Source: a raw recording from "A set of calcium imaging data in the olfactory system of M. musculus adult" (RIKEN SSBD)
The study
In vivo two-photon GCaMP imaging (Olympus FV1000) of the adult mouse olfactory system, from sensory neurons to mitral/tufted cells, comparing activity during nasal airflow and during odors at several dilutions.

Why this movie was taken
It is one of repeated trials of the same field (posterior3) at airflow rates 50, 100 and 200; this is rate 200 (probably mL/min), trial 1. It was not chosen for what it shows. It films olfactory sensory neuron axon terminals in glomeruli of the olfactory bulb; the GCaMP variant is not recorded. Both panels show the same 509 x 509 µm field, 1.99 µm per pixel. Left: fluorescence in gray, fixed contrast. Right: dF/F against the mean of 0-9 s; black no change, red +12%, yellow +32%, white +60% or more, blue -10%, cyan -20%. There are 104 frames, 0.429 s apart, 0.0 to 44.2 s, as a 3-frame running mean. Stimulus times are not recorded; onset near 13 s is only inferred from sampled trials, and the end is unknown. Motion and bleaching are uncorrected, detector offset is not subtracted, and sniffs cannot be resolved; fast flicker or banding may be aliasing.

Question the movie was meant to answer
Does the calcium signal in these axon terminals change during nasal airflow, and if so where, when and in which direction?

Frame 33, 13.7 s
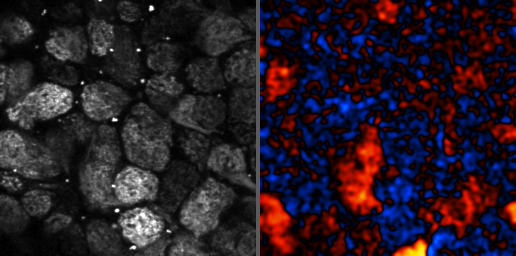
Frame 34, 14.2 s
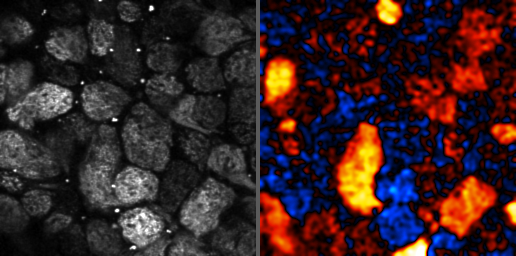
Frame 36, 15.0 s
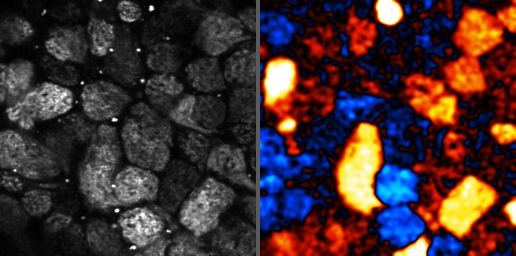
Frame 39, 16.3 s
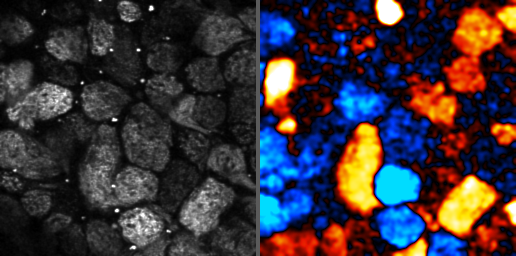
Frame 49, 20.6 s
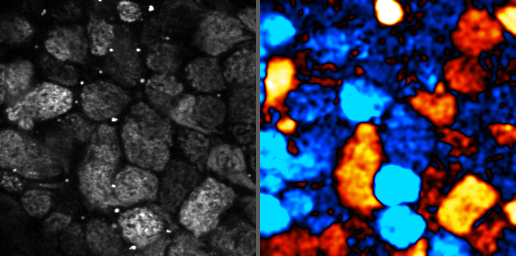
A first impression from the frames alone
The earliest responder flips from brief excitation to long suppression, and its sign depends on flow rate across trials. Seen: the channel rises first (from 13.3 s, to about 10%), is below baseline by 15.0 s, passes the display floor by 16.3 s and is still about 15% down at 31.8 s. The summary's comparison reports the same in repeats at 200, a slightly positive response at 100 and a strongly positive one at 50. Inference: a low-threshold excitatory drive may be overtaken by a stronger suppressive process at high flow, giving a non-monotonic flow code in one receptor channel. Depolarisation block in the sensory neurons, strong presynaptic feedback or odorant antagonism could each do this. Ordinary adaptation would return toward rest, not go far below it.

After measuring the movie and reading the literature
Strong airflow silences a glomerulus gentle flow excites
In one mouse's smell centre, nerve endings in one glomerulus, and in a small patch like it, stay bright when air flows gently through the nose, but under strong flow they flash briefly and within about two seconds start to fall far below their resting level.

In this mouse's olfactory bulb, a dim glomerulus at the left edge of the field reverses its response to nasal airflow as flow rises. At rate 200, its sensory axon terminals brighten within a frame of onset (13.3-13.7 s), drop below rest by 15.0-15.4 s and stay far below it until about 24 s, when other glomeruli switch off and it slowly recovers. This happened in 3 of 3 trials measured at 200 (late change -67, -60, -55%). In 2 of 2 trials at 50 it stayed excited (+118, +55%), and in the single trial opened at 100 it kept a small positive plateau (+19%). The percentages are upper limits because the display hides the black level; adding a plausible pedestal shrinks them but keeps the sign.

It is not alone. A search of the whole field found a second, small patch about 300 um away on the same edge, with the same course: excited at 50, suppressed in all three trials at 200. A few regions do the reverse. So the sign of the sustained response depends on flow at several sites, and the first reader's account of this one is right, but it is not unique. 'Earliest responder' is firm at low flow; at 200 the lead is at most one frame, and nearby areas tie.

Some measurements cut against the reading. Subtracting the adjoining, brighter and itself suppressed glomerulus shrinks the effect and in one trial reverses it; subtracting dark surround does not. Resting brightness varies twofold, and a control glomerulus grows across trials at the same rate, so time matters. Field drift suggests the rates were run in ascending blocks (inference), and order cannot be excluded. A focus shift is not the cause: trials at 100 and 200 aligned to a fraction of a pixel differ in sign. The running mean and dF/F display could not make a ten-second, rate-dependent suppression.

The cause is untested. The nearest paper I opened, Conway and colleagues 2024, shows terminals of the most odour-sensitive glomerulus moving from sustained firing to a brief burst and then below baseline as odour strengthens, not removed by blocking presynaptic feedback, and attributes it to depolarising block. The match includes the smaller rise at high strength; the slow recovery without a sharp rebound fits less well. Odorant antagonism is the main rival.

What remains new is that airflow rate, with no odour deliberately added, gives this pattern. Whether the air pushes the neurons or carries a trace odorant cannot be told. The source paper, probably Iwata et al. 2017, could not be read and its Fig. 1D may plot this field. Filtered air in random flow order, with spike recording, would settle it.

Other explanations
1. Odorant antagonism or inverse agonism from something in the airflow. About 0.22. For: other glomeruli are purely suppressed at every rate. Against: needs a faster excitatory drive in the same channel.
2. Presynaptic feedback (GABA-B / D2). About 0.12. Against: neighbours with large sustained responses lack the fall, and blockers did not remove it in the nearest known case. Not tested here.
3. Trial order or slow change of state. About 0.1. Field position drifts in the order 50, 100, 200 (inference), and a control glomerulus also grows within the three 200 trials (late +42, +62, +83%), so time alters responses. Against: the target's sign is constant within each rate measured, and two trials with nearly equal baseline (200_4, 100_3) differ in sign. Order is not recorded and cannot be excluded.
4. Motion, focus, edge or display artefact. About 0.01-0.02: pixel-aligned trials with opposite sign, recovery within the trial, and other edge glomeruli that do not flip this way.
5. Ordinary adaptation alone: returns toward rest, does not explain the loss.

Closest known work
PMC11633753 (Conway et al., Sci Adv 2024; opened): nearest. Same: OSN terminals of the most sensitive glomerulus go from sustained excitation to a transient and a drop below baseline as the stimulus strengthens; smaller peak at high strength; attributed to depolarising block. Differs: odour concentration, not airflow rate; clear rebound. What is left as new: the same pattern with nasal airflow rate as the variable, no odour deliberately added.
PMC11908152 (opened): increase-then-decrease concentration curves in mitral/tufted cells, attributed to bulb inhibition.
PMC3027679 (opened): flow rate reshapes mitral/tufted activity in rat; not OSN.
PMC13116878 (opened): basal glomerular activity depends on nasal airflow; no rate series of this kind in the passages read.
PMC12506969 (opened): mice discriminate airflow rates; interneuron imaging.
PMC7335155 (opened): antagonism in OSN terminals.
PMC9352350 (opened): OSN sensitivity maps; nothing on this in the passages read.
PMC9757753 (Tadres 2022) and PMC6596515 (Wu 2017): not available to open.

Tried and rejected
My first claim that this glomerulus is the only one to flip: withdrawn, since a tile search found a second patch and 8 tiles flipping the other way. My claim of a one-frame lead over nearly all regions: narrowed, since at 200 other areas tie or are one frame later. My 'constant peak': absolute level only; the rise from rest is smaller at 200.
Spill-over from the bottom edge as the whole early rise: rejected, since the rise peaks inside the target and falls beyond its rim (x-profile), though a part cannot be excluded.
Processing: the 3-frame running mean blurs onset and burst by about 0.4 s each way and cannot create a 10 s suppression or its rate dependence. Single-plane imaging, gamma, contrast clipping and dF/F scaling change size, not sign: a pedestal of 0.02-0.05 gives late -26 to -53% at 200, and +10 to +73% at 50 and 100. Undoing the running mean amplifies noise and was not used for numbers.

